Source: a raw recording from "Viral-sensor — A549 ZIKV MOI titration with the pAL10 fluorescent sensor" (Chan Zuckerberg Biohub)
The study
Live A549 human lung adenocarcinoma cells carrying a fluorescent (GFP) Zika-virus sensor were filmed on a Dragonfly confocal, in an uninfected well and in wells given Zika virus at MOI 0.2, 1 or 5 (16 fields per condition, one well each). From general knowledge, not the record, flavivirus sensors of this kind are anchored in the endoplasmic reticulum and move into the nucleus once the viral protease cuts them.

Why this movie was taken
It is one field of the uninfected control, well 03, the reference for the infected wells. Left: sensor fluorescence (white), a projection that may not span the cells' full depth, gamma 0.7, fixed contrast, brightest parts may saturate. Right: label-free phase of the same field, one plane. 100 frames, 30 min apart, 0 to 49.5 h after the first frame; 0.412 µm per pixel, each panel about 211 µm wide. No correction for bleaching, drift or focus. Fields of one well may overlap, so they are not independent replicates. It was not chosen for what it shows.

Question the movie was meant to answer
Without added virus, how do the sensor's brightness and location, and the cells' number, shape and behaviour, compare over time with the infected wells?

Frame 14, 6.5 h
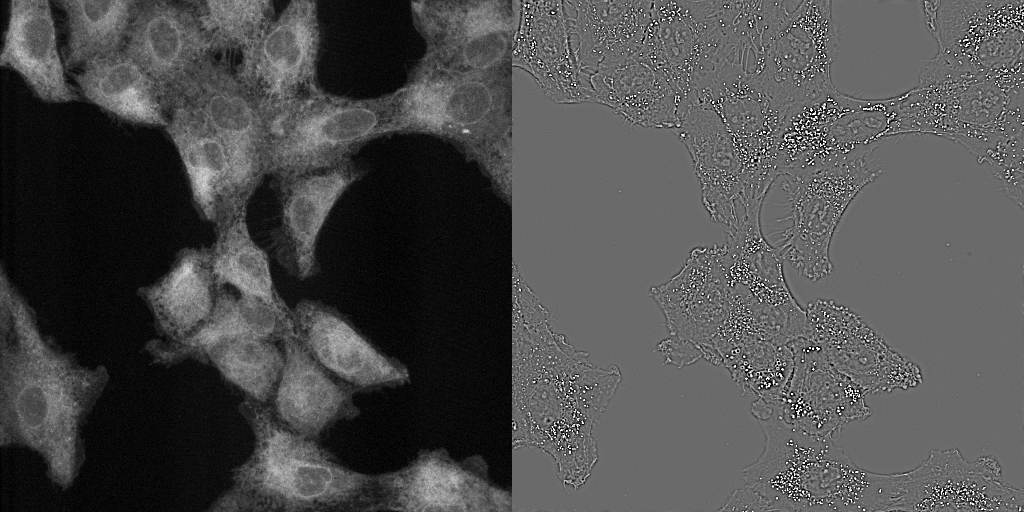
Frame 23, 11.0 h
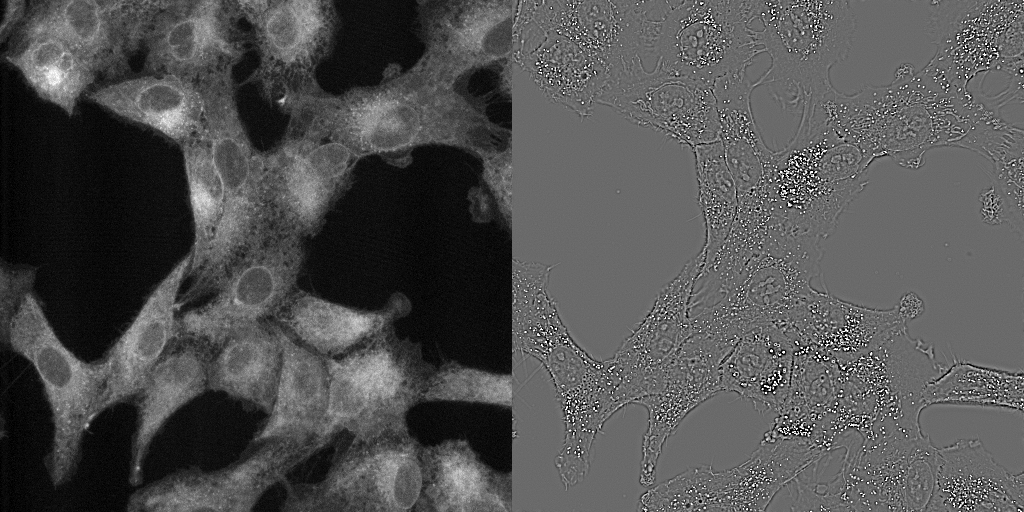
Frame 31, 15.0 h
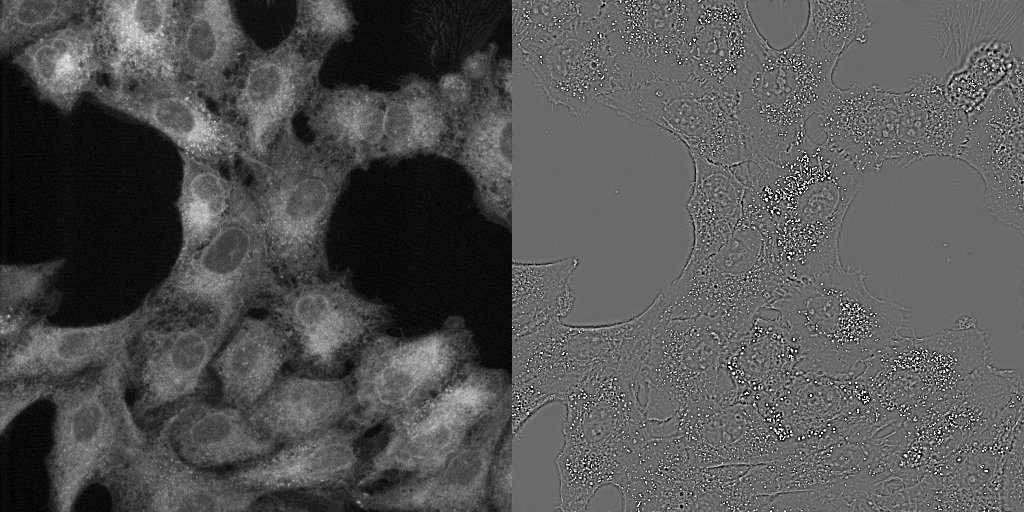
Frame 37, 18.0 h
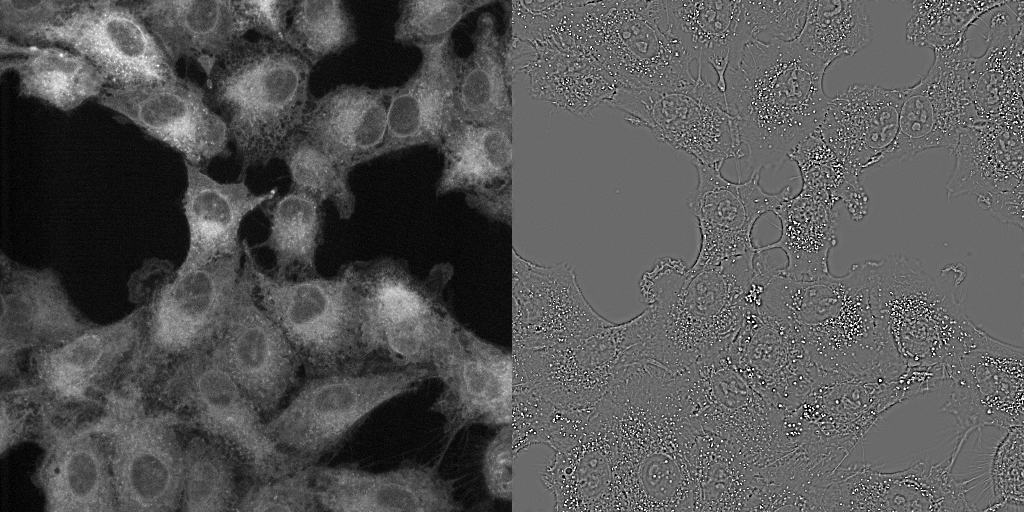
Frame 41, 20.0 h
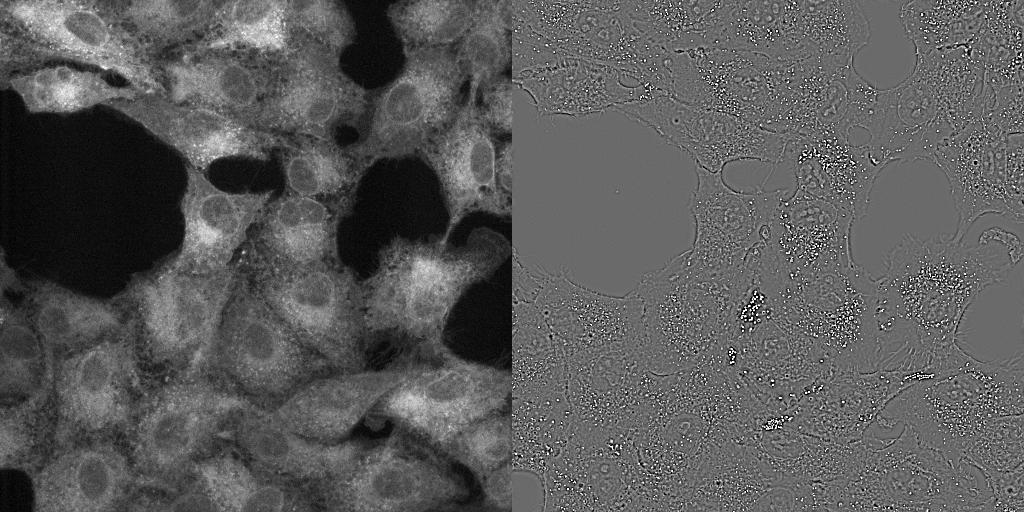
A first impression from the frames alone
Sensor is visible in retraction fibres, ruffles and thin lamellae, where little ER is expected. Hair-like retraction fibres radiate in the sensor channel at 1.0 h, and ruffles and thin lamellae carry a faint, rather even signal. Retraction fibres and ruffles are mostly plasma membrane and actin, usually poor in ER. A fraction of sensor may therefore reach the plasma membrane or be soluble. If soluble GFP exists without virus, it would also explain part of the pale nuclear signal, so this bears directly on the baseline.

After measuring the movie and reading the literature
Virus sensor also lights up cell-edge threads
In cells given no virus, a sensor thought to sit on an internal membrane network also faintly lights up hair-like threads and thin ruffles at the cell edge; some of it may be in the outer membrane, but the movies cannot settle this.

The tests that would name the pool, a membrane dye, an ER marker, photobleaching and sensor-free cells, cannot be run on these movies. The cause below is therefore inference; only the structures are seen.

When cells round up or crawl away they leave thin threads of membrane on the glass. In this uninfected field the threads, edge ruffles and thin rims carry faint sensor signal. At 1.0 h fibre peaks stand 37-61 units above a background of 8.6, against a body of about 320; ruffles and rims lie near 35-75. Phase shows the same fibres. All four other movies opened show fibres or ruffles by eye. The observation stands.

The first reader proposed sensor in the plasma membrane, or soluble GFP that would also explain pale nuclei. An infected cell offers a comparison: its nuclear GFP spilled evenly through the cell at mitosis, and its fibres measured 0.022-0.035 um times body signal. Of four uncleaved mitotic cells, two exceed this (0.17; 0.045 and 0.085 on two arcs), but both cells from the movie in question do not (0.025, and 0.021 at the noise floor). A second infected cell of unestablished sensor state gave 0.038-0.058, overlapping part of the higher range. The reference is thus one cell, fibre widths are unresolved, and the projection, whose type and depth are unknown, alters ratios between a tall rounded body and flat fibres. The projection could not create the threads, but it could shift these numbers.

Free GFP as the only source would have to be most of the body signal, which sits poorly with the ER pattern of those bodies and with a dark chromosome plate, about 91 against 403 in one cell; chromosomes may themselves exclude GFP. One group of abandoned fibres, the only one followed, kept its signal for about five hours and became beaded, which either a membrane label or sealed soluble protein would allow. Against a surface pool, two of two mitotic profiles lack a bright rim, and many contacts look dark by eye.

I lean to a minor surface-membrane pool (about 0.45), with soluble GFP alone at 0.25, fine ER at 0.2 and autofluorescence or haze at 0.1. Whether any of this bears on the pale nuclei cannot be told; haze is noted for a similar sensor.

The record has no paper. The nearest reporter I opened, FlavER, is described as ER-localised in the passages read; labelling of retraction fibres by membrane proteins is well known. What remains is a baseline caution for this sensor, not new biology.

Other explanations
(a) Soluble GFP alone (about 0.25). For: fills thin processes; the free-GFP cell does show fluorescent fibres; main f58 and f3 ratios lie within or below the reference range. Against: 2 of 4 uncleaved cells exceed the reference; bodies are ER-patterned.
(b) Fine ER in rims and wider processes (about 0.2). For: several rims grade into reticulum. Against: ruffles look smooth. Untested, no ER marker.
(c) Autofluorescence, bleed-through or haze (about 0.1). Against: fibres are sharp, and the brightest fibres measured belong to a bright cell, while one dim cell reads about 24 in its cytoplasm. Untested, no parental cells.
(d) Display gamma makes faint structures look stronger but does not create them.
These may act together. The pale nuclear signal cannot be assigned: one cell reads 312 (f55), 233 (f57) and about 91 in the darkest plate pixels (f58), and haze and free GFP are not separable.

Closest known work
Nearest opened: PMC9640912 (passages read), FlavER, an ER-anchored NLS reporter cut by flavivirus protease, built on the transferrin-receptor transmembrane segment with ER retention. Same principle; passages read report ER localisation and nuclear shift, no retraction fibres. pAL10's anchor is unknown. Left as new: only the sighting that such a sensor is visible in fibres, ruffles and abandoned threads.
PMC11203561 (passages read): ER-anchored PLpro sensor; out-of-focus light raises nuclear background in resting cells. No fibre signal in the passages read.
PMC10120322 and PMC11103717 (passages read): membrane proteins and dyes label retraction fibres and migrasomes; calcein, a soluble dye, is also listed for migrasomes, so fluorescence in them does not by itself prove a membrane label.
PMC9950420 (abstract only): swellings on retraction fibres.
PMC5383021 (abstract only): quality control that keeps some transmembrane segments from the surface.

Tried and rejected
Whole-movie ridge count: dominated by ER texture, discarded.
Angular detector on frame 3: curved fibres smear to noise; counted as not exceeding the free-GFP reference.
Cortical rim: absent in 2 of 2 profiles; blur and overlying ER weaken this, but it goes against a large surface pool.
Dark lines at many cell contacts by eye: also against a strong surface pool; not decisive, not counted.
Effective fibre width (fibre integral over rim intensity, about 0.4 um or more in main): depends on unknown fibre diameter and bundling, so not used.
other8 f84 cell: sensor state not established; reported but not used as reference.
Bead totals after about 25 h in other5 contaminated by an arriving cell.
Not run: more free-GFP cells, edge profile of the free-GFP cell, blind fibre tracing.

